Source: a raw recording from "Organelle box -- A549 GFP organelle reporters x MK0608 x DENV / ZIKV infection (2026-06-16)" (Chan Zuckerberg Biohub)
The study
Live human A549 lung adenocarcinoma cells, each well carrying one GFP organelle marker and one mCherry virus reporter, are imaged with or without dengue or Zika virus, and with DMSO vehicle or MK-0608, an inhibitor of viral genome replication.

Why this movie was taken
It is one of 16 fields from well C5, Zika virus plus DMSO; other wells with this marker are uninfected and/or given 30 µM MK-0608. Nobody chose it for what it shows. Top left: GFP-TOMM20 (mitochondrial outer membrane), maximum projection that may not span the cells' depth. Top right: label-free phase, one plane. Bottom left: mCherry pAL17, a ZIKV translocation sensor; from general knowledge, such sensors are anchored in the endoplasmic reticulum and designed to enter the nucleus when cut by the viral protease. Bottom right: merge, GFP green, mCherry magenta. Spinning-disk confocal, 0.353 µm per pixel, fixed contrast, gamma 0.7; the brightest parts can saturate. Four frames: 0, 6, 12 and 18 h after the first, which was a few hours after virus addition (exact delay and dose not given). Cells can move, divide or detach unseen between frames. No bleaching, drift or focus correction.

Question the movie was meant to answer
Do the sensor's distribution, the mitochondria or the cells change over 18 h in Zika-exposed, vehicle-treated cells, and in which cells?

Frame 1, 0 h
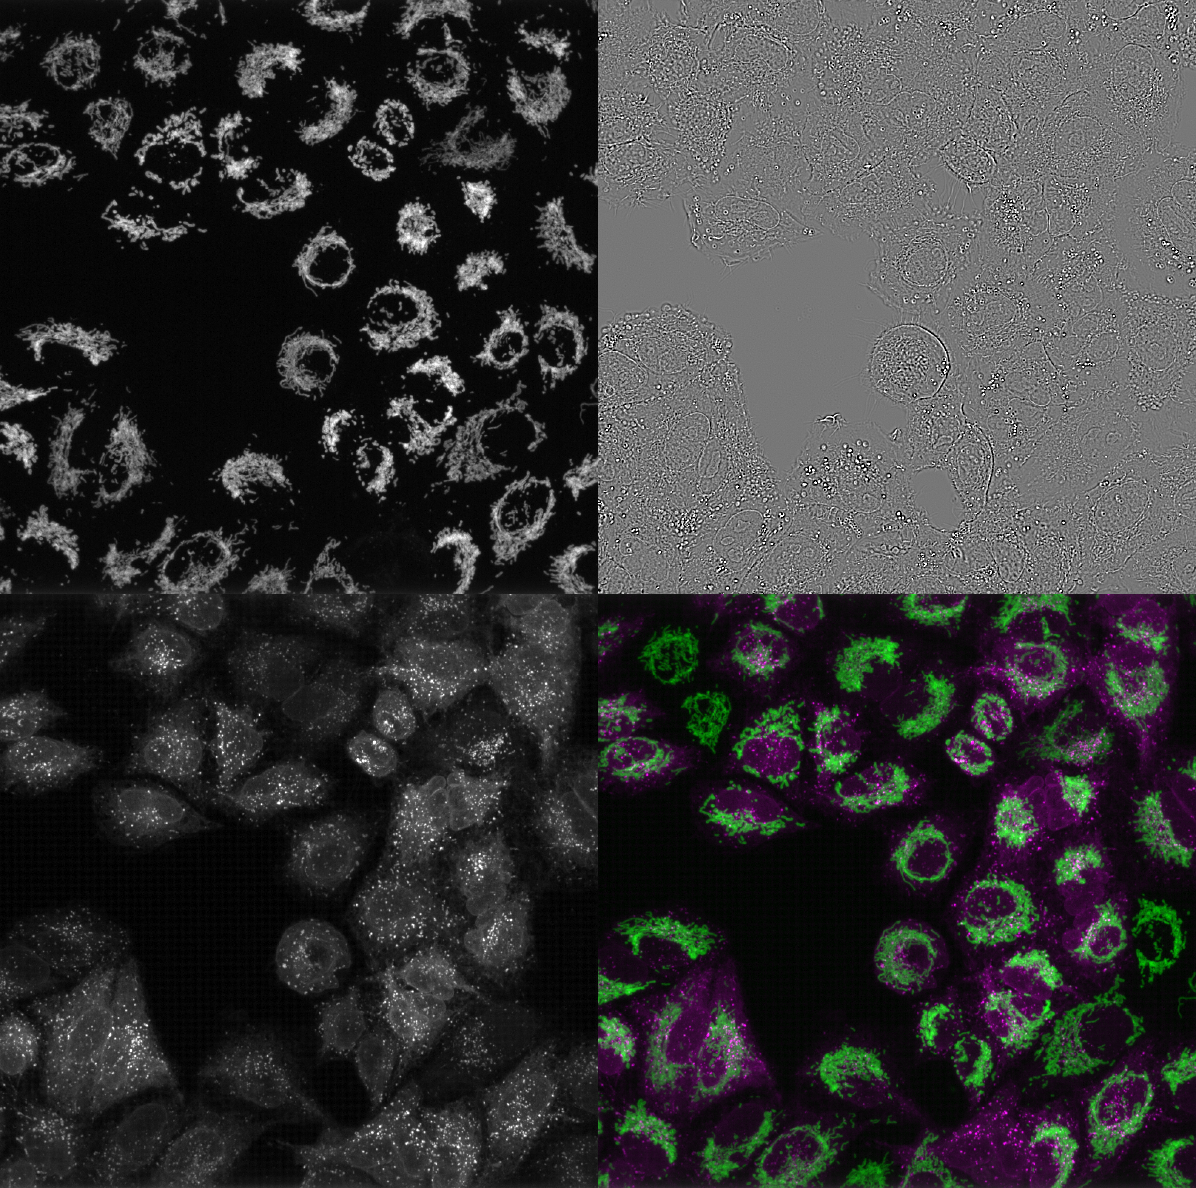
These A549 lung epithelial cells are an early-stage test bed for Zika. In other work, the virus enters by endocytosis and its RNA is translated at the ER into one polyprotein, which the viral NS2B-NS3 protease helps cut while genomes are copied in remodelled ER membrane. The sensor should stay on the ER until that protease frees its mCherry part to enter the nucleus, so nuclear gain would report viral protein activity cell by cell. DMSO leaves genome replication unblocked.

At this point most cells hold the sensor outside the nucleus, as diffuse cytoplasmic and reticular signal with faint nuclear rims, plus many bright puncta that are probably aggregates or lysosomal mCherry. No nucleus is clearly filled, so cleavage is not evident yet; this does not show which cells are infected. Sensor levels vary widely, and a few cells with clear TOMM20 show almost none, so they cannot report.

The mitochondria look largely healthy: TOMM20 outlines tubules gathered in rings or crescents around nuclei, with shorter pieces in some cells. Most cells are spread and attached beside an open gap. One is rounded yet keeps its mitochondrial ring, and two small neighbours are probably recent daughters.

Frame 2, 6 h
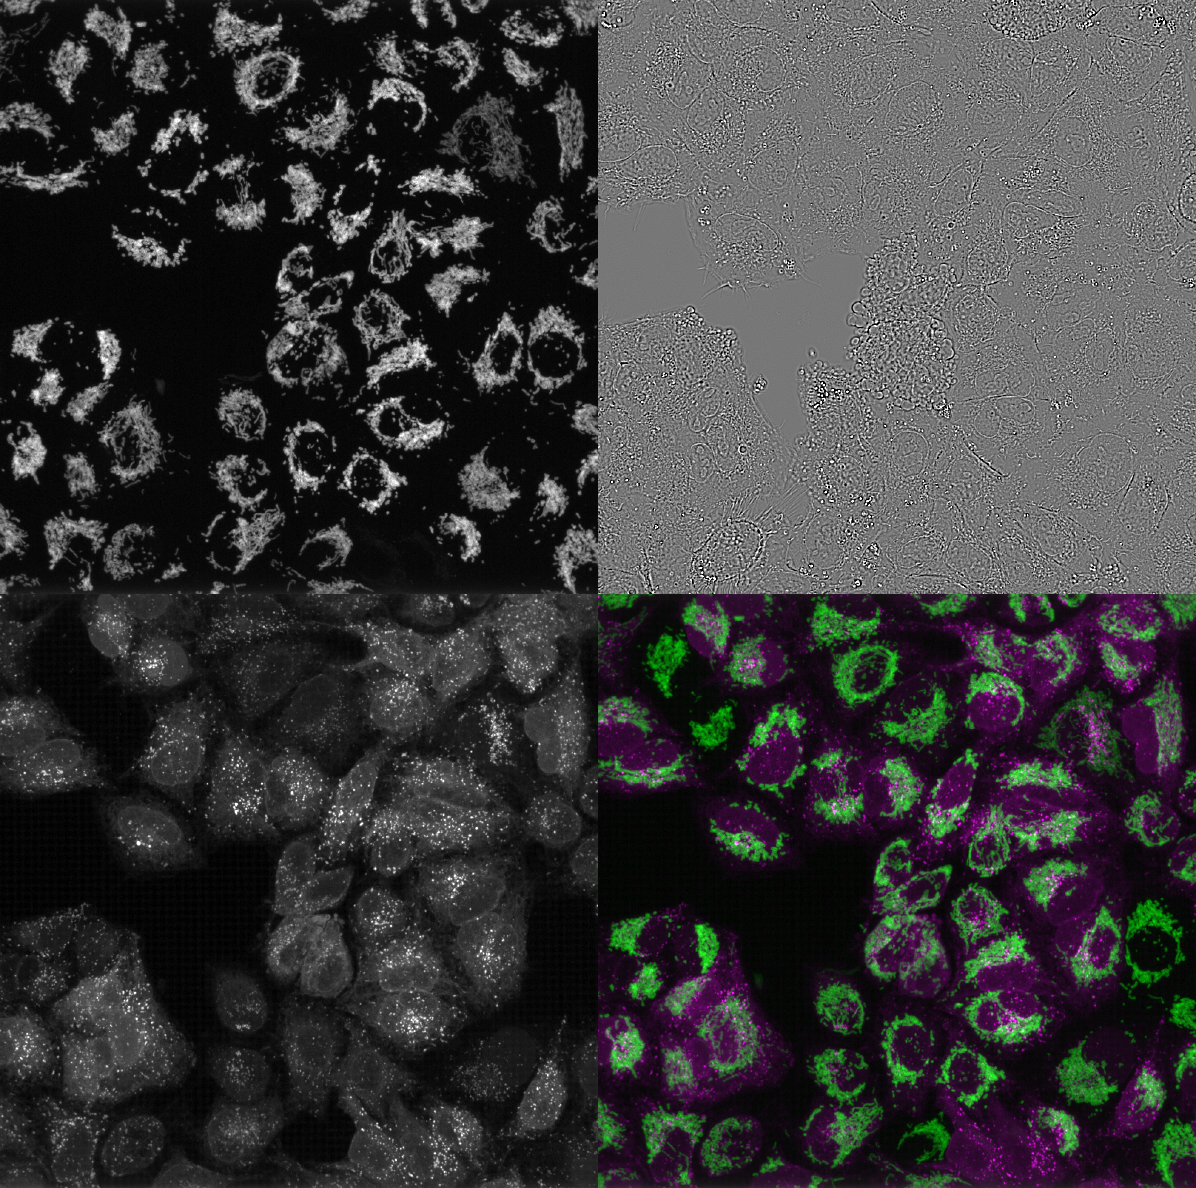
Six hours on, viral protease activity is at most just beginning. Most cells still show the sensor as cytoplasmic and reticular signal around rimmed nuclei. A few nuclei look smoothly filled: two neighbours at the upper edge outshine thin cytoplasm, and a lobed one near the right edge about matches its cytoplasm. That fits freed mCherry entering, but uninfected cells also show some nuclei like this, probably where ER lies above or below, so the reading is tentative. In the lower-left cluster nuclei are no brighter than the cytoplasm, so cleavage is not evident there. The puncta persist, and cells with almost no sensor cannot report.

The cells are still dividing and moving into the gap, which is about half its earlier area. Where a rounded cell and a flat neighbour stood at the gap's edge there are now two pairs of smaller cells, probably their daughters. Another rounded cell, held by retraction fibres with a dark, irregular centre in its sensor, is probably in mitosis. The two pairs are covered in round blebs, which could be incomplete respreading after division, stress or early death. Their mitochondria remain distinct and their sensor lies outside the nucleus, so nothing ties the blebs to the virus.

Elsewhere TOMM20 still outlines perinuclear tubules and short pieces, with no general fragmentation or collapse.

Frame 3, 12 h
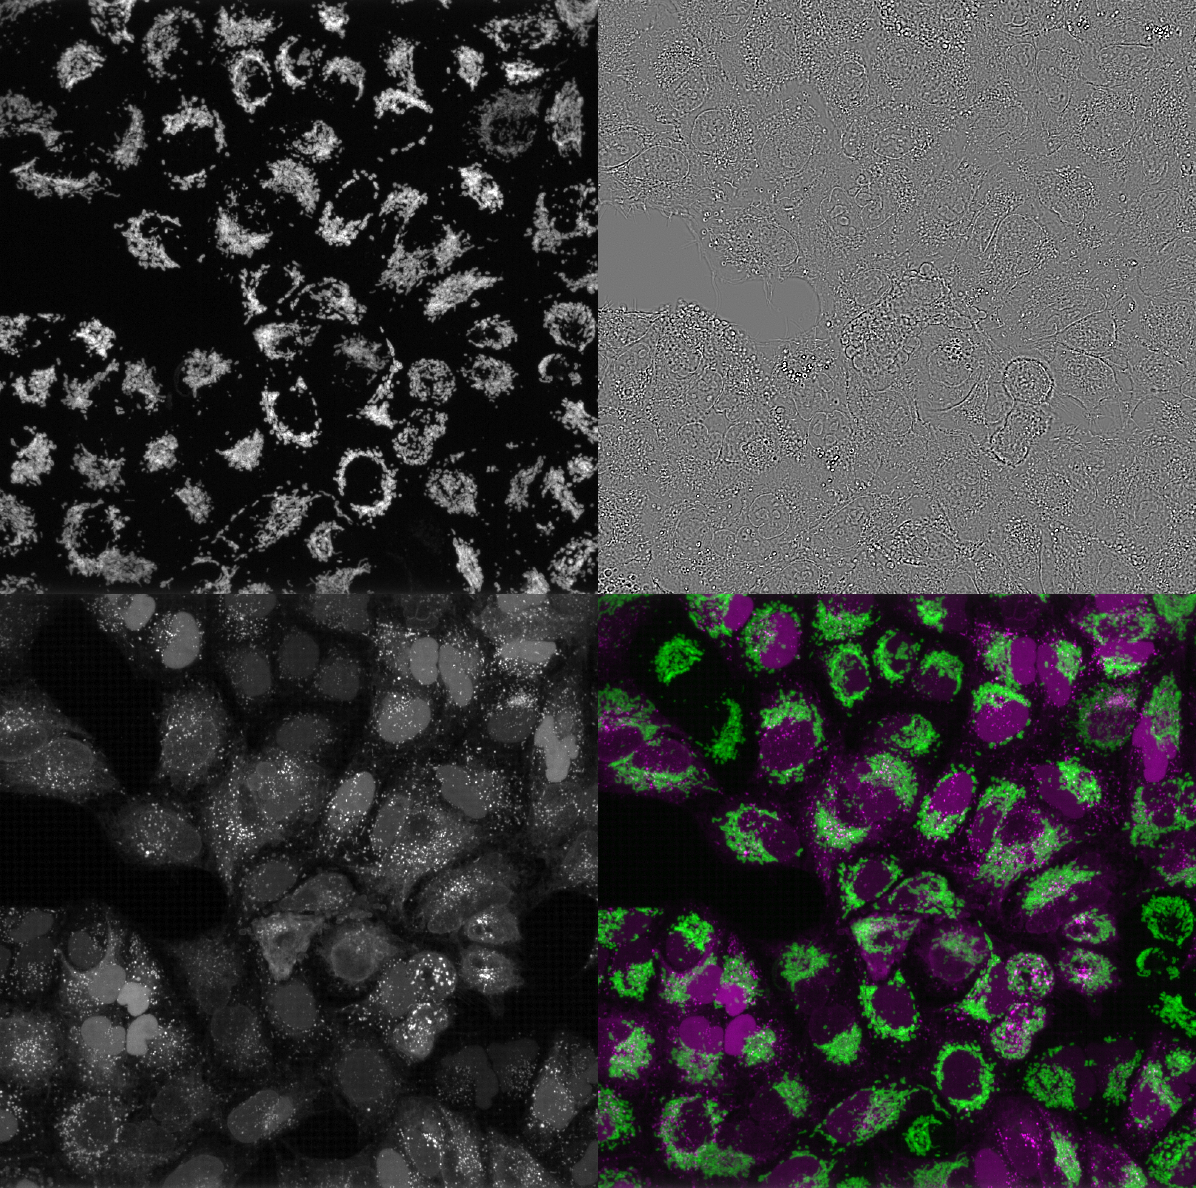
Viral protease is now probably active in many cells. Smoothly filled nuclei outshine their cytoplasm along the upper and right edges, in the lower-left cluster and in scattered central cells; the strongest exceed anything in the uninfected fields compared. This contrast is hard to explain by overlying ER or cell thickness alone, and fits cleaved mCherry accumulating in nuclei as viral protein builds up. In other work, Zika RNA synthesis in Vero cells begins about 10 to 12 h after infection (PMC4862633), so a rise at this stage is plausible. In the lower-left cluster four nuclei are filled, two of them clearly ahead. Weakly expressing cells respond too: near the upper centre several dim nuclei stand out from dimmer cytoplasm. Other neighbours still hold the sensor outside the nucleus, perhaps infected later or not at all; only cells with almost no sensor remain unreadable.

TOMM20 now outlines shorter, rounder pieces in many cells, where threads were common at 6 h. This suggests mitochondrial fragmentation, but it includes cells without strong nuclear sensor. The image is no blurrier than at 6 h, so focus is an unlikely cause; general stress could contribute.

Cells have narrowed the gap. Of the blebbed group, one cell is now flat while others keep their blebs, which favours survival over death. Two other cells have rounded up with coarse sensor clumps and granular mitochondria. They may be dividing or stressed: one has a dark central patch in its sensor, as dividing uninfected cells do.

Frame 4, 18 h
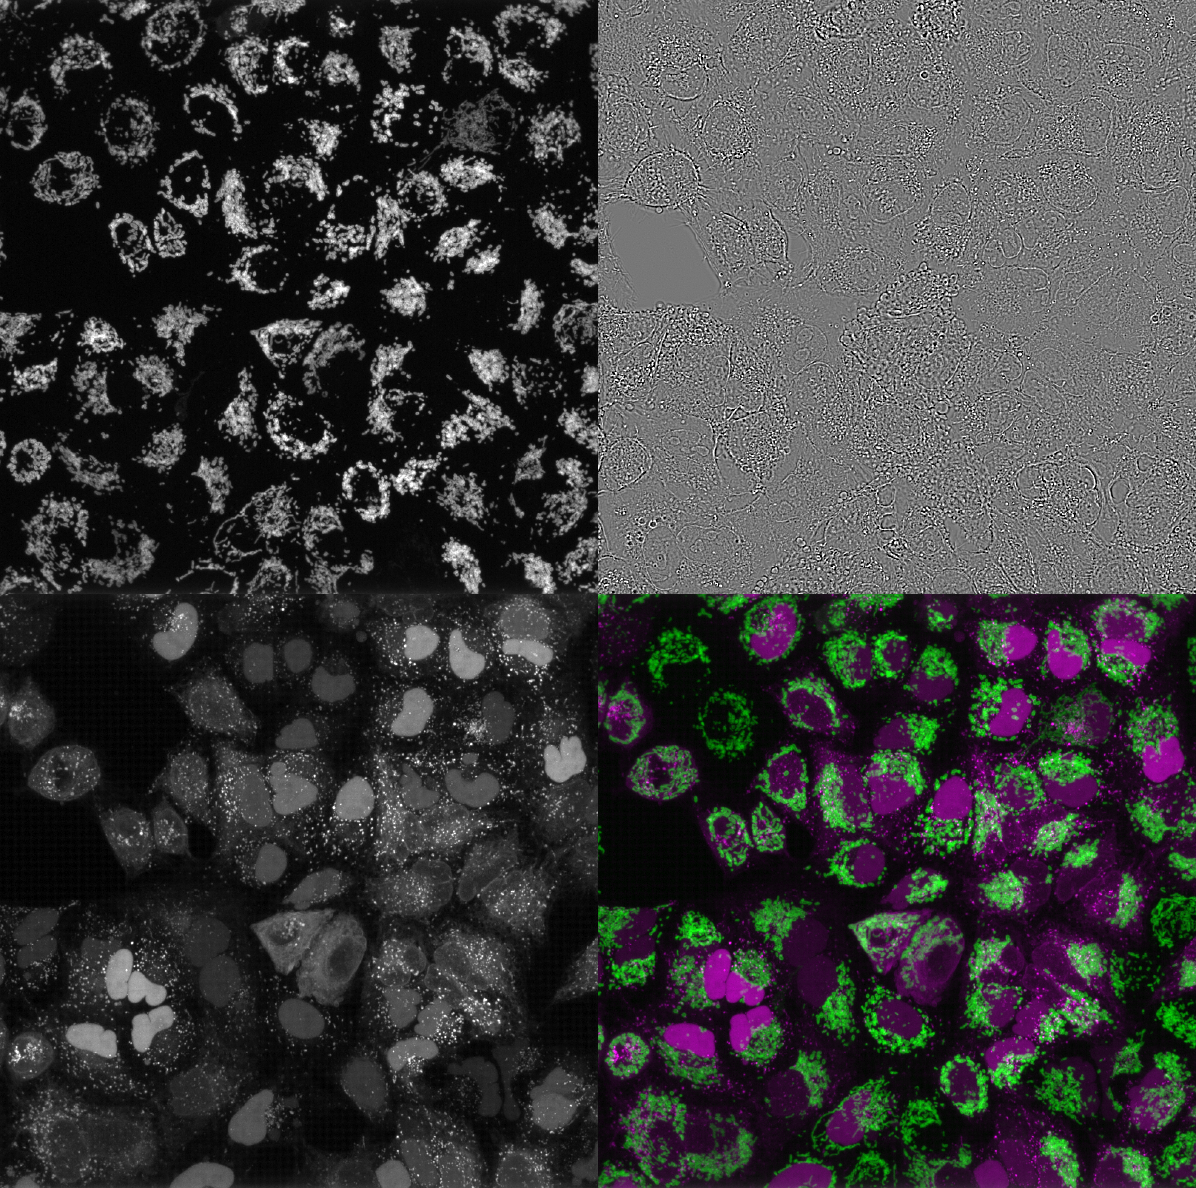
Zika protease activity has probably continued in most readable cells, with cleaved mCherry building up in nuclei as uncut ER sensor is depleted. In the lower-left cluster nuclei are now about ten times as bright as the diffuse cytoplasm, which has fallen to roughly a quarter of its 6 h level. More central nuclei are filled, including dim ones in weakly expressing cells. The response is still uneven: two adjoining central cells keep bright cytoplasm around darker nuclei, so cleavage is not evident there. Their position, smooth sensor and blebbed surface make them probable descendants of the group that blebbed at 6 h; the cell just above them has a filled nucleus.

Several sensor-filled nuclei are kidney-shaped or lobed. In other work, Zika gathers ER into a compartment beside the nucleus (PMC13517270) and cytoskeleton around it (PMC10766649); pressure from these is a plausible cause, but neither is marked, and lobed nuclei also occur in uninfected A549 cells.

TOMM20 outlines more beads and slightly thicker, rounded pieces, extending the fragmentation and suggesting mild swelling. Zika-infected retinal epithelial cells also fragment their mitochondria (PMC7381349). The link is not strict here: a cell near the upper right keeps long threads although its nucleus is filled, and beads also occur where nuclear sensor is weak.

The gap has nearly closed, and cells still divide. At its edge lie a small pair, probably daughters, and a rounded cell with a dark central patch in its sensor and mitochondria around it, probably in mitosis. The two cells rounded at 12 h are no longer distinct. Widespread death is not evident.

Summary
A549 cells carry a sensor that should stay on the ER until Zika protease frees its mCherry part to enter the nucleus. In other work, incoming RNA is translated at the ER, and genome copying then raises viral protein. At 0 h, most cells held the sensor outside the nucleus, and TOMM20 outlined perinuclear tubules. At 6 h, a few nuclei looked filled, but not clearly beyond what uninfected cells show. By 12 h, filled nuclei clearly outshone the cytoplasm in many cells, including weakly expressing ones. By 18 h, most readable cells had filled nuclei, and the brightest stood about tenfold above a depleted cytoplasm, consistent with conversion of an uncut pool. Some cells still showed no nuclear gain, and cells with almost no sensor could not report. Mitochondria shifted toward short pieces at 12 h and beads at 18 h, though some threads remained. Cells kept dividing and nearly closed the gap. One group blebbed from 6 h on and mostly survived; widespread death was not evident.

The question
Sensor distribution changes clearly: nuclear gain is absent at 0 h, ambiguous at 6 h, clear at 12 h and stronger and wider at 18 h. It is strongest in the lower-left cluster and the upper and right-hand cells, and absent in a central pair at 18 h. Another Zika plus DMSO field from this well behaves the same. Two uninfected fields, one with DMSO and one with MK-0608, show no comparable filling by 18 h, so the gain goes with virus exposure; protease cleavage is the best explanation, though infection is not marked cell by cell. Two Zika fields given MK-0608 also gain nuclear sensor, mostly later and more weakly, so the drug appears to delay or reduce cleavage rather than abolish it. Mitochondria probably fragment between 6 and 18 h. Linked pieces shorten by about a fifth in both Zika plus DMSO fields and by a tenth or less in the uninfected ones, but they also shorten with MK-0608, and not only in cells with strong nuclear sensor. The link to the virus is suggestive, from few fields and one well per condition. Crowding, division and rounding occur in uninfected wells too.

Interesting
1. Several sensor-filled nuclei are kidney-shaped or lobed at 18 h, often with mitochondria beside the indentation. A viral ER compartment may be pressing on them. Shape is clear in individual nuclei; the cause is uncertain, because lobed nuclei also occur in uninfected wells and one lobed nucleus was present at 6 h. Test with dsRNA or NS3, ER and membrane staining, scoring nuclear shape against uninfected cells.

2. The central pair without nuclear gain at 18 h has smooth, puncta-poor sensor, with nuclei at roughly a third to a half of cytoplasmic brightness. It probably descends from the blebbed 6 h group, since cells with this sensor texture and blebbed surface stay in place at every later time. A cell beside the pair, probably from the same group, does fill its nucleus. The pair may be uninfected, protected or handling the sensor differently. The appearance is clear, the explanation speculative. Test with frequent imaging, then viral RNA and interferon-response staining.

3. Sensor puncta persist around filled nuclei while diffuse cytoplasmic signal dims. They occur in uninfected cells too, so they are not made by the virus, and may be a protease-inaccessible pool such as lysosomal mCherry. Persistence as a population is fairly sure; individual puncta were not tracked. Test with a lysosomal marker and a cleavage-resistant sensor.

